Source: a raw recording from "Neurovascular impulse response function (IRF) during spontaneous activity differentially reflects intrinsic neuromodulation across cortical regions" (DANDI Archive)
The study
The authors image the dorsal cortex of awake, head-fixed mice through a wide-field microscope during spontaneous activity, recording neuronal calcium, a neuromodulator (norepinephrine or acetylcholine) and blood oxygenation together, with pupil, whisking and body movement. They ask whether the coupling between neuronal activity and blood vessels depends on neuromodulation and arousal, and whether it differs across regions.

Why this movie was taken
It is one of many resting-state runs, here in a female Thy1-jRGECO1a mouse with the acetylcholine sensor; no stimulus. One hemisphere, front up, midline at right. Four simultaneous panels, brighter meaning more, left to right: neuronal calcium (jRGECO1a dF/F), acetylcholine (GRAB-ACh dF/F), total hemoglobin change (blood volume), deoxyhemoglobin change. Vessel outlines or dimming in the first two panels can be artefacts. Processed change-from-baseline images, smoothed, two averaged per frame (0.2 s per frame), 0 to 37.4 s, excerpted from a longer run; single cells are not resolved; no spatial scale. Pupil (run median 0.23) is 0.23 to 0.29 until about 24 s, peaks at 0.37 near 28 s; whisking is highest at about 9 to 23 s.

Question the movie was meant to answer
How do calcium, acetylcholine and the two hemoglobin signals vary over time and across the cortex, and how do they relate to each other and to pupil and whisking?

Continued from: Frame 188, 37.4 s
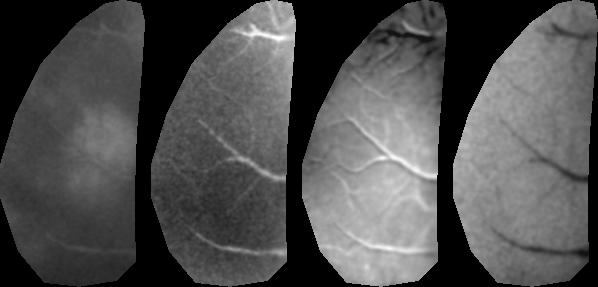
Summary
Pyramidal neurons in the dorsal cortex fire in local bursts, basal forebrain axons probably supply diffuse acetylcholine, and arterioles adjust inflow before oxygen-rich blood drains through veins. Early on, calcium came in small pulses, including brief weak flashes of a central-medial network (0.2, 0.8 to 1.0, 3.2 s), while blood volume and deoxyhemoglobin swung hemisphere-wide in roughly opposite directions. The same network, probably limb and trunk sensorimotor cortex, then fired in four strong clusters of bouts: 7.6 to about 11 s, 14.8 to about 17 s, 21.8 to about 28 s, and 35.0 s to the end. Probable pial arterioles dilated 0.6 to 1.0 s after each onset. Dilation spread beyond the patch, later becoming diffuse tissue and venous filling (26.4 to 27.0 s, 36.6 to 37.2 s). Deoxyhemoglobin fell with the bursts and recovered as inflow waned. Acetylcholine rose around bursts, mostly frontally and medially, and was low during the quiet near 33.0 s.

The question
The movie answers partly. Calcium is the most local signal, acetylcholine is graded from frontal and medial cortex outward, and deoxyhemoglobin is nearly hemisphere-wide except in veins. Total hemoglobin combines regional dilation with broad swings. Frames 9.4, 33.0 and 37.4 s show these differences; 22.0 s catches a burst before its dilation. Central-medial calcium leads arteriolar filling by about 0.8 s (correlation 0.86), but the swings before 7.4 s follow calcium only weakly. Acetylcholine follows whisking (correlation 0.75 over 1.5 s averages) and not pupil size (0.02), in line with cholinergic axons elsewhere, whose activity whisking explains better than the pupil does [PMC10238096]. The pupil widens with or after each strong burst, most (0.37) after the longest, so it lags. One clip gives few independent events. Causation and acetylcholine's vascular effect remain unresolved, partly because hemoglobin absorption clearly marks the vessel lines in GRAB-ACh. A small excess over the firing patch may be calcium-indicator light, which reached 3 to 9% of that channel in a similar microscope [PMC11177117].

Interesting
1. The central-medial network recurs with the same outline and is often among the dimmest areas just before firing (21.4, 34.8 s). Shared input or lifting inhibition could switch it. The recurrence is clear, the mechanism a guess. Body-movement alignment, sensory mapping and interneuron imaging would test it.

2. Frontal blood volume rises little or falls while medial and posterior volume is raised (27.0, 37.4 s), although acetylcholine is highest frontally. Regional constriction or diversion of flow could explain this; tissue shift could contribute. I am moderately sure of the pattern, unsure of its cause. Frontal arteriole diameter and flow measurements, with cholinergic blockade, would test it.

3. Deoxyhemoglobin falls almost together with calcium (about 0.2 s lag), before arteriolar loops visibly fill (from 7.6, 14.8 and 35.2 s); in three other recordings compared it lagged calcium by 0.6 to 1.0 s. Shared inflow could precede local dilation, although movement or unmixing error could mimic it. I have low to moderate confidence in a physiological cause. Recording blood pressure, respiration, movement and flow, including in vessels outside the active patch, would separate these.

